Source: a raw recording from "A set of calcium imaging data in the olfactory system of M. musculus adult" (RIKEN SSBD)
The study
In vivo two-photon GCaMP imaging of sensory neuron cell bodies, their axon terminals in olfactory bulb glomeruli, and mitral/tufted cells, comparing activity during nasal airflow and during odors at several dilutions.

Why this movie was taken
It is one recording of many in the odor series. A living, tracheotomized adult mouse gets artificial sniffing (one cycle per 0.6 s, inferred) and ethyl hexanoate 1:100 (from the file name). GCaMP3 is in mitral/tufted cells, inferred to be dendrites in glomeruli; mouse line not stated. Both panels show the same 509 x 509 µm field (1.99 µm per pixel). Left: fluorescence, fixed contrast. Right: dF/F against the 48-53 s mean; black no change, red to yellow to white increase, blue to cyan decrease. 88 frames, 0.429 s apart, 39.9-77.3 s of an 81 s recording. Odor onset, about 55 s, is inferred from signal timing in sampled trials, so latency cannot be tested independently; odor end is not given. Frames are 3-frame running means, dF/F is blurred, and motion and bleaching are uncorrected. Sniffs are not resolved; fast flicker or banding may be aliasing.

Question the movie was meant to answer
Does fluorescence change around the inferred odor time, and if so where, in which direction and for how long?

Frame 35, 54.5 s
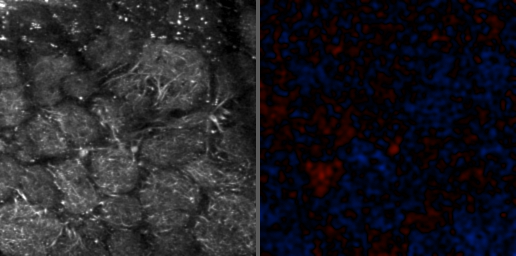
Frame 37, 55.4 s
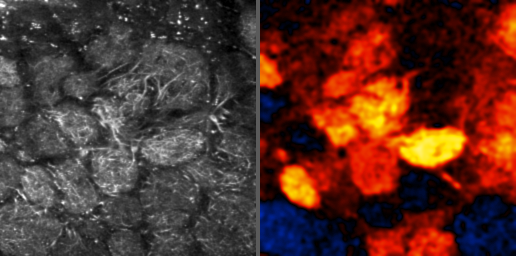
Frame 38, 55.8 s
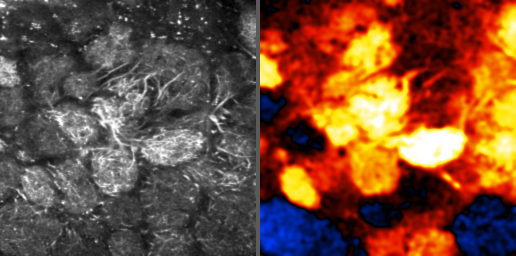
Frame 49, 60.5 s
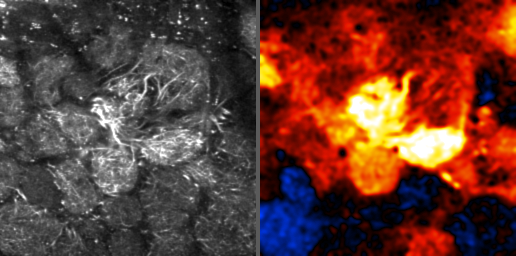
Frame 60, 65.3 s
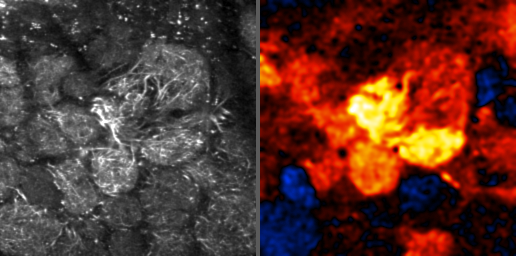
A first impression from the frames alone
Two neighbouring glomeruli change in near-opposite directions through the odor and after it. Seen: the left-of-centre glomerulus that is late to respond (notes 7 and 9) and the glomerulus above the oval that sinks at the end (note 11) occupy the same place, a link the notes did not make. It is at or below baseline at 55.4-55.8 s while the oval is strongly active. It is raised by about 57.5 s as the oval goes silent, and slightly raised near 69-70 s while the oval is still low. It returns to baseline near 71.7 s as the oval turns positive, then falls below baseline by 75.6-76.9 s. A glomerulus in the same place also dips at 42.9 s while lower airflow-following glomeruli rise. Inference: the oval may inhibit its neighbour through short-axon or periglomerular cells, or the two may have receptors of different affinity and read opposite ends of the concentration course. The final suppression lags the oval's return by about 4 s, so a fast direct link is not shown. This is one pair picked from many, so chance is possible.

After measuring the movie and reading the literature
Two neighbouring smell units swap at odor edges
In three of three recordings of one mouse brain field, one small olfactory-bulb unit falls silent just after a smell starts and returns after it ends while the unit above it does roughly the reverse, but the timing at the end speaks against the small unit controlling its neighbour and the real cause was not tested.

The tests that could show a link between these glomeruli (silencing the oval, a dilution series, sensory terminals) cannot be run on this dataset's available movies. The cause below is inferred; the time courses are measured.

In 3 of 3 movies of one field, two glomeruli at the lower left swap at the edges of the odor. The oval peaks at 55.8 s (+109 to +132%), is below baseline from about 57.5 s, and becomes active again at 71.3 s. The glomerulus above stays flat to 55.8 s, rises to +30 to +42%, bumps again after 67.3 s and is near baseline by 71.3-72.1 s. The pair is the most negative of the oval's 22 pairs over frames 35-88, and ranks 3rd to 5th of 253.

"Near-opposite through the odor" is too wide. From 58 to 67 s the two decline together (r = +0.32 to +0.64), and after 71 s the relation is inconsistent. The final dip lies inside pre-odor variation, and the 42.9 s dip is absent in one repeat.

Averaging over three frames, with slow GCaMP decay, smears times by about half a second but cannot create opposite changes lasting many seconds. It does make the order at odor onset undecidable. Surrounding light may make much of the neighbour's plateau: subtracting 0.7 of it leaves 0 to +9%, although the offset bump remains.

The oval as controller is not supported. At inferred odor end the neighbour rises by about 7-20 points while the oval moves about 1, and its half-fall precedes the oval's half-return by 1.5-2.1 s. The bump is shared by 7 of 23 glomeruli. The neighbour as controller fits the lag, but a glomerulus 349 um away gives the same lag and correlation.

Several results go against my reading that no special link exists. The pair ranks first of 253 at 55-60 s in every movie. Pre-odor correlation is negative in all three. Strongly negative pairs are more frequent nearby (3 of 40) than far away (3 of 213). The oval is probably at a fluorescence floor, which could hide small changes.

I favour separate responses to the odor, the oval perhaps excited at low concentration and suppressed at high. Nearly half of mitral/tufted glomeruli rise then fall with concentration (PMC11908152), but concentration was not varied here. Four other glomeruli also rise late, but only the oval, 1 of 23, met the criteria for all three phases. That single reproducible course is what remains new; I could not find the source paper to see whether it is shown there.

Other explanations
1. Oval inhibits neighbour through short-axon or periglomerular cells: about 7%. FOR: neighbour flat while the oval peaks; near -0.9 at onset; negative pre-odor correlation. AGAINST: at odor end the neighbour rises and half-falls before the oval's clear return, and during the odor they move together. The onset does not decide: neighbour half-rise precedes oval half-fall by only 0.2-0.5 s, within the smear of 3-frame averaging and GCaMP decay. The floor could hide small changes in the oval.

2. Neighbour inhibits oval: about 5%. FOR: best correlation (-0.85 to -0.90) with the neighbour leading by 2 frames. AGAINST: not specific, since a distant glomerulus gives the same lag and value; the neighbour's fall from +30-42% to +16-23% during the odor does not release the oval; residuals unrelated.

3. What suppresses the oval (a separate question, compatible with the best explanation): broad inhibition from many active glomeruli about 50%; reduced sensory input, by adaptation or depolarization block, about 35%; untested.

4. Surrounding-tissue or out-of-focus light makes a large share of the neighbour's plateau: about 40%. FOR: dark gaps below and to the left follow the same course; subtraction at 0.7 leaves 0 to +9%. AGAINST: the +9 to +19% offset bump remains at 0.7; the gap signal is itself partly scatter from the neighbour. If true, the pair reduces to an early dip and an offset bump in the neighbour.

5. Drift, focus, bleaching or display: under 2% (3 of 3 repeats).

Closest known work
Nearest: PMC11908152 (opened at passages). Mitral/tufted glomeruli in awake mice: nearly half rise then fall with increasing concentration, most in sensitive glomeruli, with a model based on interglomerular inhibition. Same: non-monotonic mitral/tufted glomeruli. Different: separate concentrations and other odors; the passages read do not describe a return after odor end or an opposite neighbour. Left as new: only the reproducible on, suppressed, on-again course of one glomerulus in one field, with its return about 4 s after inferred odor end.

PMC8059884 (opened at passages): biphasic glutamate responses in 3.5% of glomerulus-odor pairs; mitral/tufted suppression nearly always accompanied by reduced glutamate. Same: biphasic glomeruli. Different: 2-4 s odors; argues against lateral inhibition.

PMC3578271 (opened at passages): OFF and inhibited juxtaglomerular neurons. Same: odor-offset responses. Different: single cells, not a glomerulus with two active epochs.

PMC6367436 (abstract only): strong lateral inhibition is scarce and comes from scattered glomeruli.

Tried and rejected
- Drift or focus: main-movie shifts at most 0.3 px.
- Single-trial chance: rejected; trial correlations 0.99-1.00 (oval), 0.92-0.97 (neighbour). Selection among pairs is not removed by this.
- Trial-to-trial coupling: none found, r = -0.03, low power.
- Distance dependence of correlation with the oval: Spearman 0.35, p = 0.12, not significant but in the direction of more negative when closer.
- Surround subtraction: anticorrelation stays, rank weakens at weight 0.9, plateau nearly vanishes.
- Corrections to my first report: neighbour flat through 55.8 s, not 56.2 s; oval peak at 55.8 s; the onset order is not decisive; the weak negative correlation at 57-67 s came from the switch, and from 58 s it is positive.
- First oval outline was tilted wrongly; fixed for checks.

